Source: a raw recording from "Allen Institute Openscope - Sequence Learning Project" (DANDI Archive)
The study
Head-fixed mice on a running wheel passively watch three 2 s greyscale natural movie clips (A, B, C) while four visual cortical areas are imaged at two depths each, before, during and after training on the fixed sequence A-B-C.

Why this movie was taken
It is one of many recordings made to compare activity across areas, depths and training; this excerpt was not chosen for its content and may be uneventful. It shows repeats 356-366 of 500, 36 min into a training session, with one earlier training session on record. Awake female mouse 687158, 128 days old, Cux2-CreERT2;Camk2a-tTA;Ai93, has GCaMP6f in upper-layer excitatory neurons (brighter when a cell fires). Two-photon imaging, primary visual cortex (V1), 183 µm deep. Left: fluorescence. Right: the same field as dF/F against each pixel's median in this clip, black 0% to white +51%; flickering speckle is noise. Single plane, 1.19 µm pixels, 142 frames over 59.32 s (about 0.42 s each, 4 raw frames averaged), smoothed, motion-corrected by the authors. Clips run back to back: A starts at -1.2 s, B at 0.8, C at 2.8, A at 4.8, and so on, a 6 s cycle. Running speed (cm/s, 3 s means from 0 s): 10 1 0 0 0 0 7 26 20 10 7 23 23 22 11 10 23 29 29 26.

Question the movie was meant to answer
Does activity of V1 neurons relate to the clips of a repeated sequence, and do cells come to predict it?

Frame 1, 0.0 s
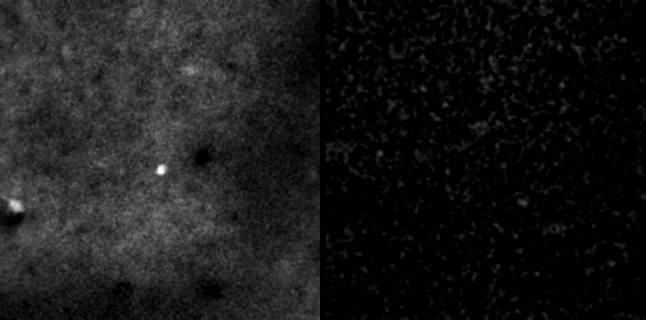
Layer 2/3 excitatory neurons of mouse V1 are the cells being filmed, crossed at 183 µm by their somata and a dense felt of dendrites and axons. Visual drive arrives from thalamus through layer 4, recurrent and feedback inputs shape it, and spikes admit calcium that brightens GCaMP6f. The sensor outlasts the spikes by hundreds of milliseconds and each frame averages about 0.4 s, so a burst should appear as a soma lighting up over one or several frames. In other work, upper-layer V1 cells respond sparsely to natural movies, and locomotion often raises their gain. After hundreds of A-B-C repeats, the test is whether cells follow particular clips, or fire before a clip they have come to expect; running must be separated from both.

Now, 1.2 s into clip A with the mouse moving at about 10 cm/s on average, the population is mostly quiet: dF/F shows speckle and only a few faint soma-sized patches, none clearly a transient. Resting fluorescence is mainly diffuse neuropil, with dark gaps that are probably vessels. The compact bright body near the centre is almost absent from dF/F, so its brightness is steady; it could be an overfilled cell or autofluorescent material rather than a firing neuron.

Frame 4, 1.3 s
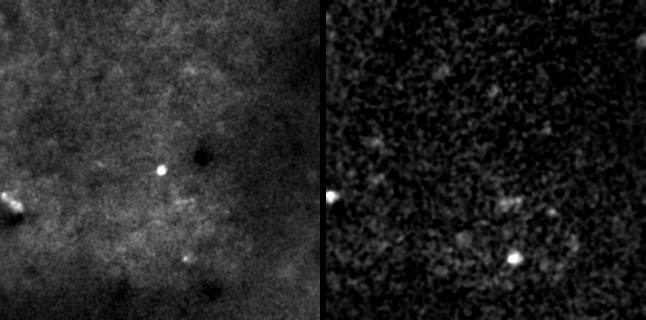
A few layer 2/3 neurons fire around the switch from clip A to clip B, while most of the population stays near baseline. A compact source at the lateral field edge, next to a dark gap, brightens at about 0.8 s and stays bright. Another below and right of centre appears at 0.8 s and has dimmed only slightly by 1.3 s, so it too is still near its peak. The strongest new arrival at 1.3 s, lower in the field, also shows as a new bright point in fluorescence; it is probably a soma, or a thick dendrite cut by the plane.

Weak signal also rises across the felt of processes from 0.8 s, which could be shared synaptic drive or a slight axial shift. The late cell fits a visual response to B's opening. The earlier ones, averaged across the boundary, could reflect late A, B's onset or anticipation, and running is also slowing around now. Only recurrence at this phase can separate these. The central body remains steady.

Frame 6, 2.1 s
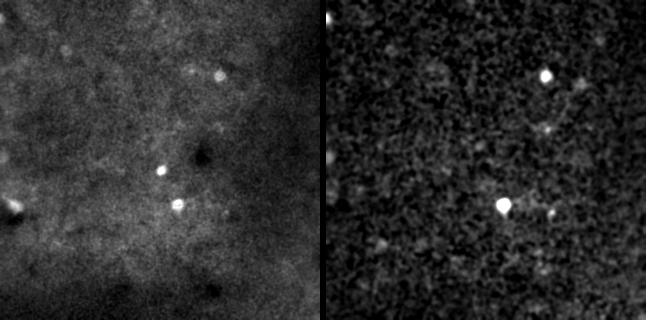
Different layer 2/3 neurons now fire one after another within clip B, on top of a shared rise across the felt of processes that reaches about 6% above its usual level by 2.1 s. The lower cell that lit at 1.3 s has dropped to less than half by 1.7 s, and the lateral-edge source fades over the same interval. Such a quick fall suggests a few spikes followed by calcium clearance and GCaMP6f unbinding. At 1.7 s a cell in the lower lateral field flashes, already faint by 2.1 s, while one at the upper lateral corner stays bright across both frames. At 2.1 s two well-separated somata peak: the strongest, just below the steady central body, jumps from near baseline within one frame, while the upper one showed a weak rise at 1.7 s.

These cells probably prefer different image features or moments in B, so a changing scene recruits them in turn. Their separate, unsynchronised onsets argue against one global arousal or movement effect for the somata. The shared rise could be common visual drive, or arousal, and spontaneous firing remains possible until the next B.

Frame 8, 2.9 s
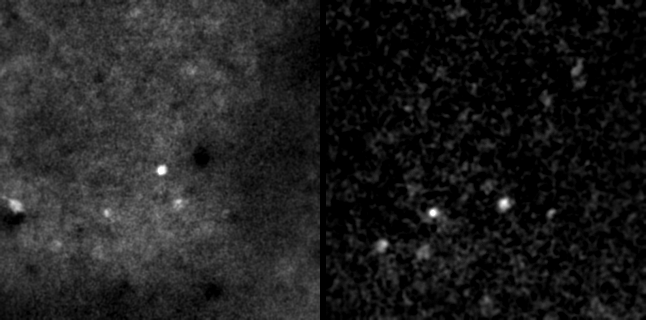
Activity passes to new layer 2/3 neurons as clip B gives way to C, and the shared background signal drops. The strong soma below the central body stays above the display limit at 2.5 s and has partly faded by 2.9 s, so it probably fired a longer or larger burst. The upper soma instead falls to a weak glow by 2.5 s, consistent with a few spikes. A lateral neighbour about 40 µm away, faint at 2.1 s, peaks as it falls, and a second nearby cell brightens weakly; both are nearly gone by 2.9 s, as is a small source beside the strong soma that peaked at 2.5 s.

At 2.9 s a compact cell in the lower field appears within one frame. The lower lateral cell that flashed at 1.7 s also strengthens again, so it is active both mid-B and at the switch. Both may be responding to C's opening, but late-B drive or anticipation remains possible so close to the switch. The weaker signal from the felt of processes suggests reduced shared input, perhaps from the new scene or slowing; slight axial movement could mimic it.

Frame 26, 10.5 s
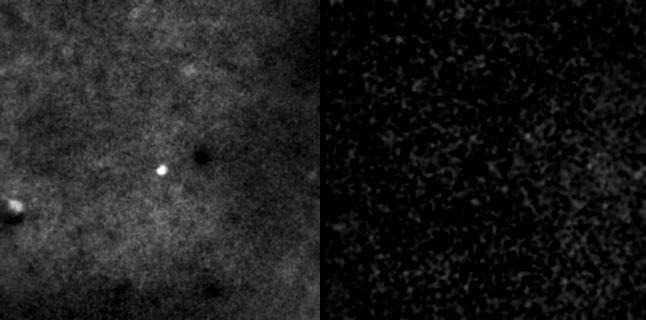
Layer 2/3 output thins to isolated bursts as the mouse stops running (10 to 1, then 0 cm/s), and by 10.5 s, late in C, no cell stands out. The strongest event is a soma in the upper field that saturates dF/F from 3.8 to 4.6 s, in the second half of C, then is dark by 5.5 s. It fired when the mouse was almost still, so spiking does not require running, though lower arousal could be reducing gain elsewhere. A corner cell also fires strongly early in the next C (9.3-9.7 s).

The second cycle now tests recurrence, with mixed results. The strong soma below the central body, lit at 2.1 s in B, is silent at 8.0 s, as is its upper partner. The mid-C burster relights in the same place at 9.7-10.1 s, at the same phase, but far more weakly. Keeping its moment while varying in strength fits other V1 work, in which natural movies evoke precisely timed but variable spiking episodes (PMC8397750). A small source beside the strong soma reactivates at 6.7-7.2 s, across the A-to-B switch, in the same place as at 0.8 s; it also fired late in B at 2.5 s, so it is not evidence of prediction.

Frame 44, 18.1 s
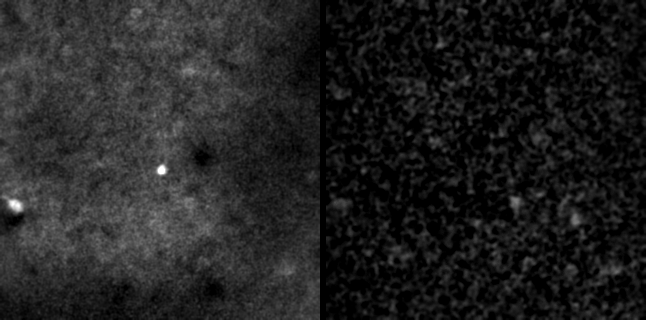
Layer 2/3 output stays sparse while the mouse is still, yet some cells keep their place in the sequence. The mid-C burster saturates again at 16.0 s, 1.2 s into C, making three consecutive C clips with a weak middle response, this time at complete rest. An upper-edge soma fires about half a second into two consecutive A clips (11.4 and 17.2 s), and a small upper cell flashes at the B-to-C switch at 14.7 s as it did at 8.8 s. Drive from particular images explains these most simply.

Mid-A, at both 11.8 and 18.1 s, weak signal also rises across the felt of processes and the same lower lateral patch brightens, with a fall between them. In other V1 work, neuropil responses to gratings were more reliable than those of nearby somata (PMC5519560). The first rise came at rest, so running is not needed.

The late-B pair of 2.1 s stays dark at 14.3 s; a different upper lateral soma fires there instead. A resting-bright body beside the dark gap, with a process leaving it, flares at 16.8 s, at the C-to-A switch. It is a neighbour of the edge source seen at 0.8 s, and the steady central body argues against gross movement.

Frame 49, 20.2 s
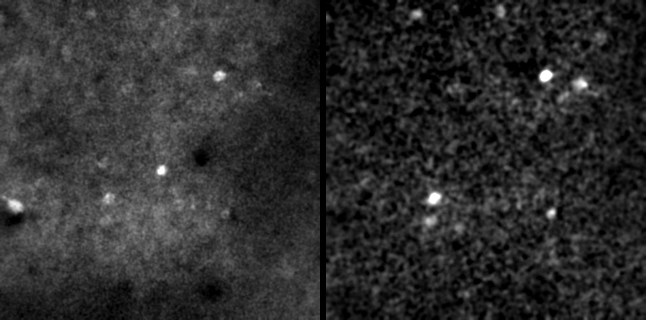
Layer 2/3 output is recruited more broadly late in clip B, with several cells firing together as running returns (0 to 7 cm/s on average). Shared signal falls to near baseline at 18.5 s, late in A, then rises across the felt of processes from 19.8 s to about 7% at 20.2 s. A lower-field soma fires briefly at 18.9 s, around B's onset, is dark for two frames, then fires much more strongly at 20.2 s, so B may drive it twice. The strongest upper soma begins at 19.8 s and saturates by 20.2 s, when its lateral neighbour and a small lower lateral source also light.

The upper soma, its neighbour and the lower lateral source sit exactly where cells fired at 2.1-2.5 s, three cycles earlier at the same phase. That favours late-B drive to particular cells. The upper soma skipped the two B clips shown while the mouse was at rest, so returning locomotor gain may have helped, although activity at 14.3 s shows that running is not essential for late-B firing in others. Axial movement could add some of the weaker shared signal.

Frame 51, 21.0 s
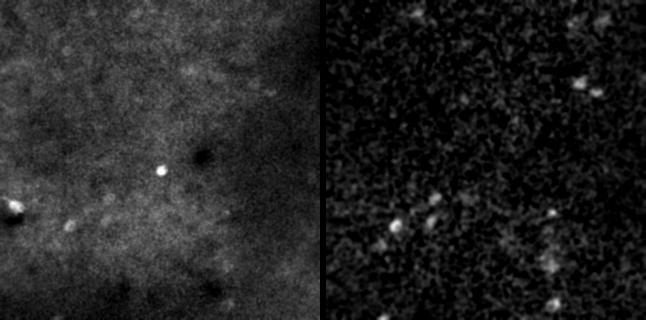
Layer 2/3 output peaks in the last moments of clip B, then passes to other neurons as C begins. The strongest upper soma is already fading at 20.6 s, when its lateral neighbour peaks, repeating their order at 2.1-2.5 s. Another cell beyond that neighbour, an upper-edge cell and the cell just below the strong lower-field soma also flare. All have dimmed by 21.0 s, so their drive probably weakened around the switch while calcium cleared. The small lower lateral source outlasts them. A different lower-field soma now appears within one frame, along with weaker sources farther down.

Signal across the felt of processes also falls at 21.0 s, much as it did at 2.9 s, at nearly the same phase, when lower-field cells also came on. Most of those cells are different this time; only one lower lateral cell lights weakly in the same place. The shared drop at both switches still favours clip-related drive. Running is rising (7 to 26 cm/s on average), so slowing does not explain it; slight axial movement still could. Firing just before C may simply follow late-B imagery rather than predict C.

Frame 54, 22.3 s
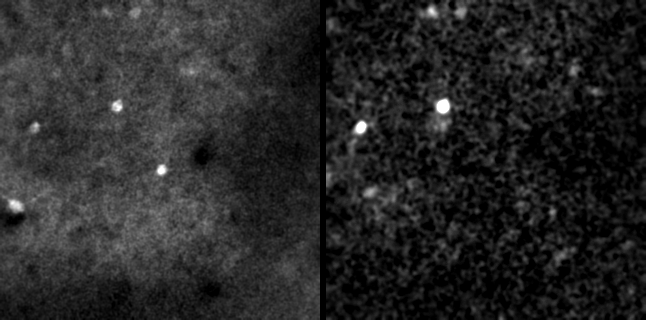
Layer 2/3 output moves through clip C in quick turns, with strong bursts in a few cells rather than the whole population. The lower-field soma from C's opening fades by 21.5 s and is dark by 21.9 s. As it fades, an adjoining lower lateral pair peaks and an upper lateral cell re-flares. That re-flare suggests renewed spiking rather than slow calcium decay. The dim centre of the lower-field soma fits GCaMP6f excluded from the nucleus, supporting a cell body.

By 21.9 s the mid-C soma in the upper field jumps from baseline to saturation, and it stays there at 22.3 s, when a second, about 0.1 mm away, joins it. The first lies exactly where a soma fired at 4.2 and 16.0 s and weakly at 10.1 s, so it has now responded in four consecutive C clips. It fires in C whether the mouse is still or running fast, with a strength that varies, which points to C's imagery more than to locomotion.

Weak signal across the felt of processes rises at 22.3 s. C's imagery or running (26 cm/s on average) could drive it, as could slight axial movement.

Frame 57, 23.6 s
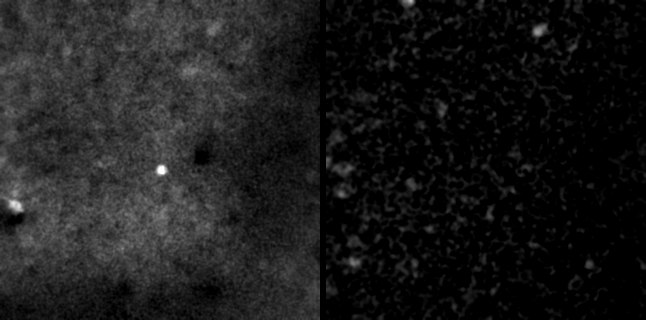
Layer 2/3 output hands over once more as clip C ends, then nearly falls silent early in A. At 22.7 s the mid-C soma and its partner are still strong, and a soma just below the steady central body jumps to saturation. An upper lateral cell flashes for that frame alone. The soma below the central body lies nearly 20 µm from the one that fired late in B at 2.1 s, so it is probably a different cell taking its own turn late in C. By 23.1 s it and the mid-C pair are fading.

At 23.1 s, around A's opening, a new group lights: a lower lateral soma, an upper-edge cell, another upper cell, and a compact source just above the bright body beside the dark gap. That source is separate from the body and process that flared at 16.8 s. A's onset, late-C imagery or anticipation could drive the group.

By 23.6 s most of these bursts have faded, and signal across the felt of processes has fallen. Running averages 26 cm/s here, so locomotion alone does not sustain activity. A's scene may drive this population poorly at this moment, though axial movement could add to the shared dimming.

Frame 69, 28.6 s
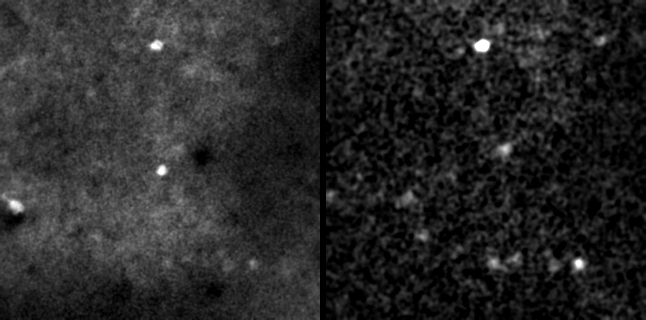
Layer 2/3 output stays sparse through a full A-B-C pass, with single cells taking brief turns, until several fire together late in C. One upper lateral soma saturates mid-A (24.0 s) and is fading by 24.4 s, and one lower lateral cell is weakly lit early in B (25.2 s). In B, the upper soma that fired at 2.1 and 20.2 s saturates at 25.7-26.1 s, and a ring-shaped soma beside the central body brightens. As the upper soma fades at 26.5 s its lateral neighbour flares, the third time this order appears; all are nearly dark by 26.9 s. Far fewer cells join than at 20.2 s despite faster running (20 cm/s on average), so locomotor gain does not explain late-B strength by itself.

The body beside the dark gap also brightens at 26.1 s, which weakens its link to the C-to-A switch.

At 28.6 s, just before A, an upper soma saturates, and a lower-field group lights. That soma is well away from the mid-C burster, which stays silent in this C after four responses. Late-C imagery or anticipation could drive the new group. Signal across the felt of processes rises too, so input is shared, although slight axial movement could contribute.

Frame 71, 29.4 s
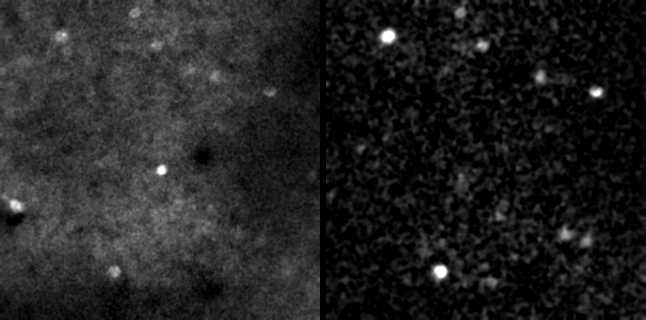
Layer 2/3 output passes to a new set of neurons as clip C gives way to A, in staggered bursts. The upper soma that saturated at 28.6 s fades over the next two frames, and the brightest lower lateral source is gone by 29.4 s, so their spiking probably stopped or dropped sharply near the switch. At 29.0 s, about 0.2 s into A, an upper soma jumps to saturation and stays there, while an upper lateral one peaks and then dims. That second source adjoins the late-B soma, but its centre is offset by about 5 µm, so it is probably another cell. A farther lateral cell strengthens by 29.4 s, when a lower-field soma flares within one frame. The upper-edge soma that fired early in A at 11.4 and 17.2 s is lit again, weakly, at 29.4 s.

The edge source near the dark gap that lit at the A-to-B switch (0.8-1.3 s) now brightens at a C-to-A switch, so it does not mark one transition. A's opening could recruit these cells in turn, though the 29.0 s onsets could also reflect late C or anticipation. My suggestion that early A drives the population poorly now looks weaker: these cells fire at similar phase with slower running (10 versus 26 cm/s on average).

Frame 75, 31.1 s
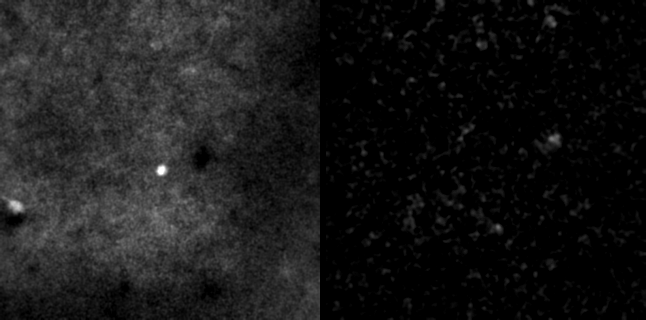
Layer 2/3 output shifts to new neurons through the second half of clip A, then falls steeply around the switch to B. The early-A upper soma fades from 29.9 s, and the lower-field soma is gone by 30.3 s, so neither kept firing strongly. A soma below the central body is weak at 29.9 s, saturates at 30.3 s and is nearly dark at 30.7 s, suggesting a short burst. It lies 15-40 µm from the two seen near here in B and C, so neighbouring cells in this patch are each taking different moments of the sequence rather than one cell answering all three clips.

Signal across the felt of processes, raised since late C, holds at 29.9 s and falls late in A, much as at 12.6 and 18.5 s. These recurrences at rest and while running favour drive that weakens with A's closing imagery. The drop at 30.7 s is abrupt, but the central body and the tissue around the vessel gaps stay in place, so axial movement is possible rather than shown. No cell strongly marks B's opening.

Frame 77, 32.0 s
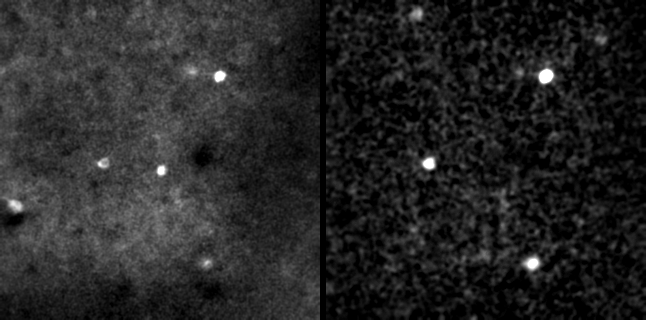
Layer 2/3 output rebuilds within clip B as a few neurons are driven hard, while most of the population stays near baseline. By 31.6 s, about 0.8 s into B, the upper soma has jumped from baseline to saturation and a lower-field soma is firing too. Both strengthen by 32.0 s, so they probably kept spiking across both frames. At 32.0 s a soma beside the steady central body lights within one frame; its ring shape fits GCaMP6f kept out of the nucleus.

The upper soma and the ring-shaped neighbour of the central body occupy the same places as the pair that fired at 26.1 s, one cycle earlier at nearly this phase. The upper soma also fired in B at 2.1 and 20.2 s, so this is its third B clip in a row. B's imagery is the simplest cause, and slower running (7 versus 20 cm/s on average) did not prevent it. Firing this long before C argues against anticipation of the switch.

Weak signal also rises across the felt of processes, as at 19.8 s, so shared drive may recur here.

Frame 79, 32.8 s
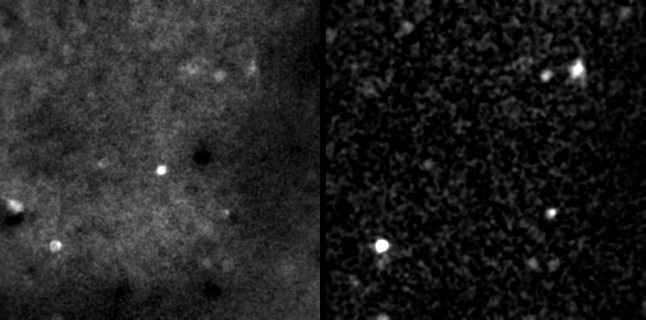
Layer 2/3 output passes to other neurons in the last moments of clip B, while the cells driven mid-B shut down. The upper soma is still above the display limit at 32.4 s but much weaker by 32.8 s. The ring-shaped neighbour of the central body fades faster, and the lower-field soma has fallen to half by 32.4 s, so its spiking probably dropped first. A cell beside that lower-field soma brightens weakly at 32.4 s, then dims with it.

The upper soma's lateral neighbour flares at 32.4 s and fades, as it did one frame after the upper soma's peak at 2.5, 20.6 and 26.5 s. With both cells in the same places, this is a repeating late-B sequence. A second upper lateral cell, about 15 µm from the neighbour, saturates only at 32.8 s, around the switch, so late B or C's onset could drive it. A lower lateral soma comes on at 32.4 s, before C, and strengthens by 32.8 s. It was also lit around the B-to-C switch at 2.9 and 26.9 s, so late-B imagery, C's opening or anticipation could all contribute.

The small lower lateral source lights again at 32.8 s, too early to credit C confidently, and shared background drops slightly.

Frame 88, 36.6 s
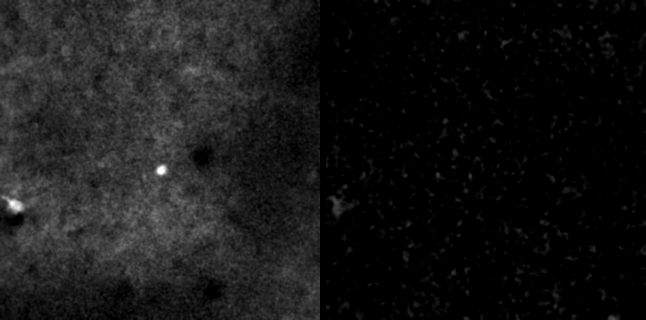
Layer 2/3 output thins through clip C and nearly stops late in A, although running has picked up (7 to 23 cm/s on average). By 33.7 s, in C, the late-B lower lateral soma has gone dark and the upper lateral cell lit at the switch has faded; a lower-field soma fires, in the same place as at 9.7 and 21.5 s in earlier C clips, with weaker upper cells. At 34.5 s the upper lateral soma that joined the mid-C burster at 22.3 s saturates, again late in C, with a short process that is probably a proximal dendrite, then is nearly gone by 35.3 s. Late-C imagery or anticipation of A could drive it.

At 35.3 s, early in A, an upper and a lower lateral cell are lit, both dark by 36.2 s. Both lit at 23.1 s, also at A's opening, so A's first images probably drive them.

Shared signal is not raised at 36.2 s, unlike mid-A at 18.1 s, so A's imagery does not lift it every time. It falls further at 36.6 s, as in late A before. The body beside the dark gap and its process brighten weakly at 36.6 s while the central body and tissue stay in place, which fits calcium in that cell better than movement.

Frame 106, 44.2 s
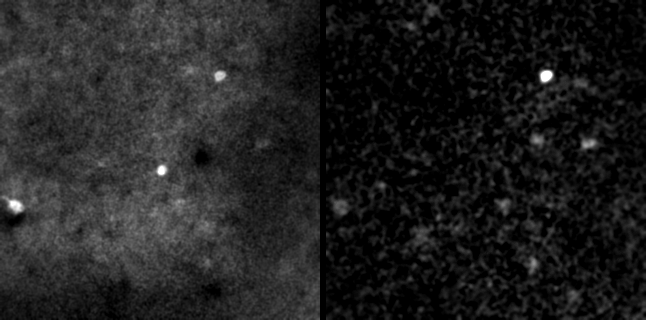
Layer 2/3 output keeps its clearest clip-related response: the upper soma saturates at 37.9 and 44.2 s, about 1.1 and 1.4 s into B. Together with 20.2, 26.1 and 32.0 s this is its fifth consecutive B clip, and it is dark just before B at 36.6 s, early in C at 39.1 s and at B's opening at 42.9 s. It fires despite slower running the second time (11 versus 23 cm/s on average), so it probably follows B's imagery. Its lateral neighbour follows weakly at 38.3 s.

The strongest other event is the bright body beside the dark gap, which saturates with its process at 37.0 s and fades over about two seconds, far more slowly than the other bursts. Prolonged spiking, or slow calcium clearance in a heavily labelled cell, could explain this.

At 40.4 s, late in C, the upper lateral soma of 22.3 and 34.5 s fires almost alone. At 41.2 s the lower lateral soma and upper-edge cell of 23.1 s light again at A's opening. Signal across the felt of processes rises weakly early in A, drops sharply late in A (42.5 s), before B begins, and returns by 44.2 s with several weaker cells. That favours shared clip drive, though axial movement remains possible.

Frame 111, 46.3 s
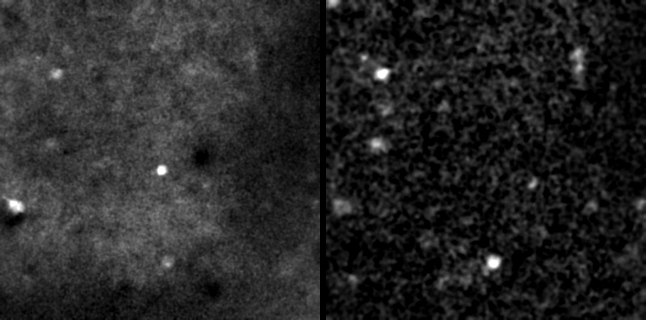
Layer 2/3 output hands over from late B to clip C, and that handover repeats with the same cells. The B-locked upper soma is much weaker by 44.6 s, just before the switch, as its lateral neighbour brightens, one frame behind it as at 2.5, 20.6, 26.5, 32.4 and 38.3 s. A lower cluster weakly lights. The simplest reading is that successive B images drive the two cells in turn, perhaps helped by recurrent connections.

A small upper cell appears at 44.6 s, peaks at 45.0 s and is gone by 45.4 s. It flashed at the same switch at 8.8 and 14.7 s, so it recurs here without doing so in every cycle. Its onset precedes C, so late-B drive or anticipation could explain it. Shared signal drops at C's opening, as at 2.9 and 21.0 s.

Within C, the corner cell seen early in C at 9.3 s and a lower-field soma are bright at 45.4 s; the soma is dark by 45.9 s, while one above the dark-gap source keeps firing. At 46.3 s, an upper and another lower-field soma saturate within one frame as shared signal rises, as at 22.3 s, despite slower running (10 versus 26 cm/s on average). C's imagery probably contributes, though anticipation of A or axial movement remains possible.

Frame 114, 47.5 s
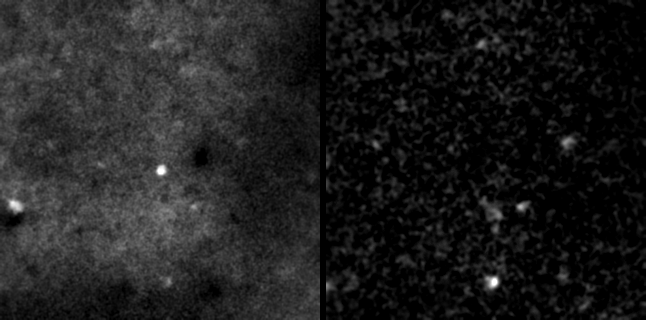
Layer 2/3 output passes from late-C neurons to others as A begins, again in staggered bursts. The upper soma that saturated at 46.3 s weakens by 46.7 s, when the lower-field soma is still strong, and both are dark or nearly so by 47.1 s, so their strong firing probably stopped before or around the switch. At 46.7 s a soma diagonally below the central body jumps to saturation and stands out in raw fluorescence. It is still bright at 47.1 s and fades by 47.5 s. Averaged so close to the switch, that burst could be late-C drive, A's onset or anticipation.

At 47.5 s, about 0.6 s into A, another lower-field soma, farther down than the first, flares within one frame. The lower-field soma that flared at 29.4 s is more than 60 µm away, but a weak source stood in this same place then and at 5.5 s, both about 0.6 s into A. A's opening imagery may therefore drive this cell with variable strength. A source beside the central vessel gap stays weakly lit from 47.1 s. Shared signal falls, as at 23.6 and 29.4 s, favouring clip-related drive, though axial movement remains possible.

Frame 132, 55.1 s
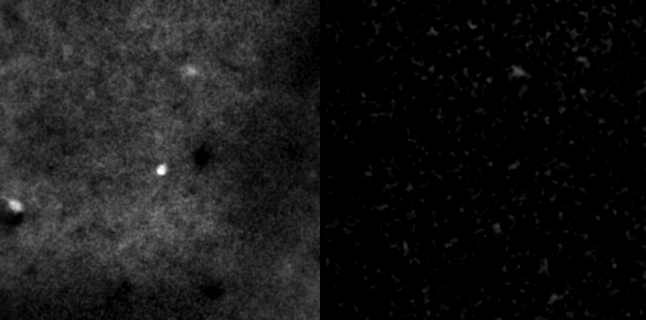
Layer 2/3 output repeats its clearest clip-related response: the upper soma saturates at 50.1 s, 1.3 s into B, after being dark at B's opening and dark again 0.5 s into C. This is its sixth consecutive B clip, across average running speeds of 7 to 23 cm/s. Its lateral neighbour flares at 50.5 s as it fades, so the late-B handover also repeats. Drive from B's imagery remains simpler than prediction.

A resting-bright soma on the other side of the upper soma is less selective: weakly raised at 50.1 s and in late C (52.6 s), strongest mid-A (53.9 s), and still faint in early B. It is not part of that handover.

Other cells take brief turns. A group near and below the central body fires late in A (48.4 s), one lower-field soma strongly, and is gone by 48.8 s. An edge cell fires mid-C (51.7 s), then the upper lateral late-C soma of 22.3, 34.5 and 40.4 s again (52.2-52.6 s) with weaker neighbours, and two lower-field cells mid-A. Shared signal rises in late B and weakly mid-A, then falls by 55.1 s with running averaging about 29 cm/s on both sides. This favours clip drive over locomotion, though axial movement could still contribute.

